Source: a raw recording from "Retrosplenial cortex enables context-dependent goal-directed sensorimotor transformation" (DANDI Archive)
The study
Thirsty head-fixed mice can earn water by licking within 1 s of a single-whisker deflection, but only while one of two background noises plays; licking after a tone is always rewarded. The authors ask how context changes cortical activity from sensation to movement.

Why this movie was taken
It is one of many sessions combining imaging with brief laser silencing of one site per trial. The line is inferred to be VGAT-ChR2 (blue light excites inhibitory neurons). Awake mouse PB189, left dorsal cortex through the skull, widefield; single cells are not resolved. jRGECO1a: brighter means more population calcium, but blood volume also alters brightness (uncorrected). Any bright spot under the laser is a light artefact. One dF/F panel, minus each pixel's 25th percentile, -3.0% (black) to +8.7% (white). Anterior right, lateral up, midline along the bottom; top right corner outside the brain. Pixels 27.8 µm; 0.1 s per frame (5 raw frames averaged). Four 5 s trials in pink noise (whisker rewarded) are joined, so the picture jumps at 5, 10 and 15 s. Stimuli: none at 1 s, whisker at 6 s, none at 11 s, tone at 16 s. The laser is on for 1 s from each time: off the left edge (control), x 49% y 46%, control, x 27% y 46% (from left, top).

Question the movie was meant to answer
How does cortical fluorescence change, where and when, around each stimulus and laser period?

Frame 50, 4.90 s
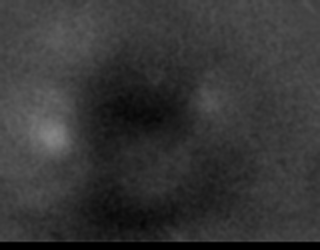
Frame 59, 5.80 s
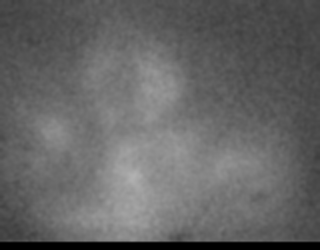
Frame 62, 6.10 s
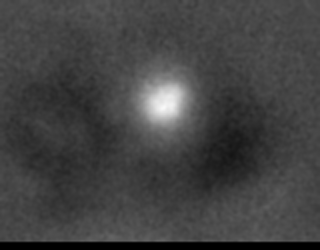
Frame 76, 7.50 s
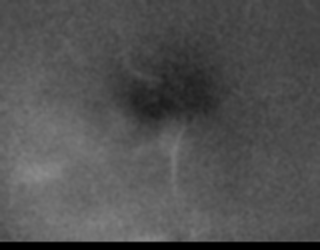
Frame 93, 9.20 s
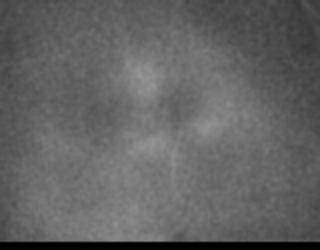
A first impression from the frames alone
A lateral somatosensory module and the orofacial band often take opposite states. Much the same small territory is an island of activity while the band is quiet (3.9, 15.2-15.3 s) and an island of quiet while the band is active (5.6, 14.2 s, probably also 14.8 s). At 3.4-3.9 s activity passes from band to module. The notes treat the quiet pocket and the active patch separately; their overlap suggests one module with two opposed states. Inference: lateral inhibition, competition between whisker and jaw behaviours, or movement-related suppression of one body map by another. It is not obligatory: both fall at 14.9 s and both are raised in broad events.

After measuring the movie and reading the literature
Whisker and mouth cortex: no see-saw detected
In a few moments a small, probably whisker-related patch of one mouse's cortex is bright while the nearby mouth area is quiet, or the reverse, but over this 20 s clip the two are opposed no more often than chance, and four other short clips show no see-saw either.

What could not be tested comes first: this is a 20 s excerpt without jaw or whisker tracking, so the cause of any alternation is unknown, and the main clip alone cannot exclude a moderate opposition (partial r interval -0.29 to +0.34).

The whisker and mouth maps are neighbours in somatosensory cortex. The first reader saw a small lateral patch bright while the tongue-jaw band was quiet, and dark in much the same place while the band was bright, and proposed one module with two opposed states.

The pictures are real. The patch is 1.2-1.5 mm across near x 44%, y 37% and reaches almost +5% in frames 38 and 40; in frames 35-36 the band was at +4.6 to +4.8% with the patch below baseline. These frames are unlit, and module variability is several times smaller in a tdTomato mouse. The patch covaries with the whisker motor position and lies about 1 mm from the whisker-evoked response, so it is probably rostral whisker or perioral cortex.

The overlap is partial: 3 of 5 pockets lie mostly inside the frame-40 island (99, 70, 93%), frame 144 only 32% and the 14.8 s pocket 0%.

The rule fails. In the main clip 5 of 14 jointly strong frames are opposed, against 6.9 by chance, and 0 of 26 in raw traces; re-centring gives 7 of 15. Excess opposition appears in 0 of 4 other calcium clips, from two mice in all. Band-to-patch hand-overs follow 2 of 7 band peaks, 2.1 expected.

Some values lean the other way, none significantly: fast changes -0.10 and -0.09, trial 3 alone -0.18, and a more active band at the 16 deepest pockets (p=0.07), though those split 5 up, 5 down. An opponent signal of half a module s.d. would shift r to -0.21; a quarter would be missed.

Processing matters. Removing the hemisphere mean makes even the calcium-free control negative (-0.26; 9 of 11 opposed). Averaging five raw frames hides events faster than 0.1 s. Joining trials across the 15 s splice shapes the apparent contrast of frame 154, and the reader's excerpt of vivid frames can create the impression of a rule.

Neighbouring domains fluctuating partly independently on a shared signal is the best account, about 75%; inhibition between maps is unsupported and untested. The source paper maps averaged links among these areas. Esmaeili et al. (PMC8285666) found learned orofacial suppression after whisker stimulation, an evoked phenomenon. What remains new is one unexplained episode at 3.3-4.1 s.

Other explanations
The percentages for 1 and the best explanation compete; 2 and 3 can coexist with either.
1. Lateral inhibition or reciprocal switching between body maps: about 8%. For: frames 35-40, 142-144. Against: no excess of opposed frames in 0 of 5 calcium clips. No perturbation tests the mechanism; a weak or behaviour-gated form could be missed.
2. Whisker and jaw movements at different times drive each map: plausible for the 3.3-4.1 s episode, about 40% as a contributor, wholly untested (no tracking here). For: module-wM1 co-variation.
3. Blood volume, splice or laser artefact: about 5% for the islands themselves. For: no haemodynamic correction; trial 4 starts low, which shapes frame 154. Against: 3% changes within 0.1 s, unlit frames, module s.d. 0.31% in the tdTomato movie against 1.0-2.2% in calcium movies; that movie is another mouse.
4. Processing creates opposition: mean regression yields a negative partial r in tdTomato (-0.26), so a small negative value would not be evidence.

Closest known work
PMC13313688 (source; opened in part): same kind of mice and signal, averaged baseline correlations with whisker and orofacial regions linked through wM1/2. Same: module covaries with the wM1 position and has little direct residual link to the band in three of five clips. Differs: no single-event description.
PMC8285666 (Esmaeili 2021; opened in part): nearest opened result for whisker cortex up with orofacial cortex down; after whisker deflection, expert mice transiently suppress tongue/jaw S1 and M1 on hit trials. Differs: evoked, trial-averaged, learned, delayed-lick task; here spontaneous and not consistently opposed.
PMC5328594 (spontaneous mesoscale motifs) and PMC10860602 (whisking-related inputs to wS1): abstracts only.
Left as new: nothing established; only one unexplained band-to-module episode.

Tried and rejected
Partial correlation with hemisphere mean and with an external mean, lags -0.5 to 0.5 s; centre-minus-ring contrast; frame differences; high-pass; opposed and same-sign counts at three thresholds; top and bottom 10% module-contrast frames; hand-over counts in both directions; leaving out frames 30-46; per-trial values (main clip -0.18 to +0.47); injected-signal control; bootstrap interval. No significant opposition in any calcium clip; the only interval wholly below zero is the tdTomato control. Shift and phase nulls cross trial joins, so p values are approximate, and many tests were run without correction. Not possible: raw frames, full session, tracking.

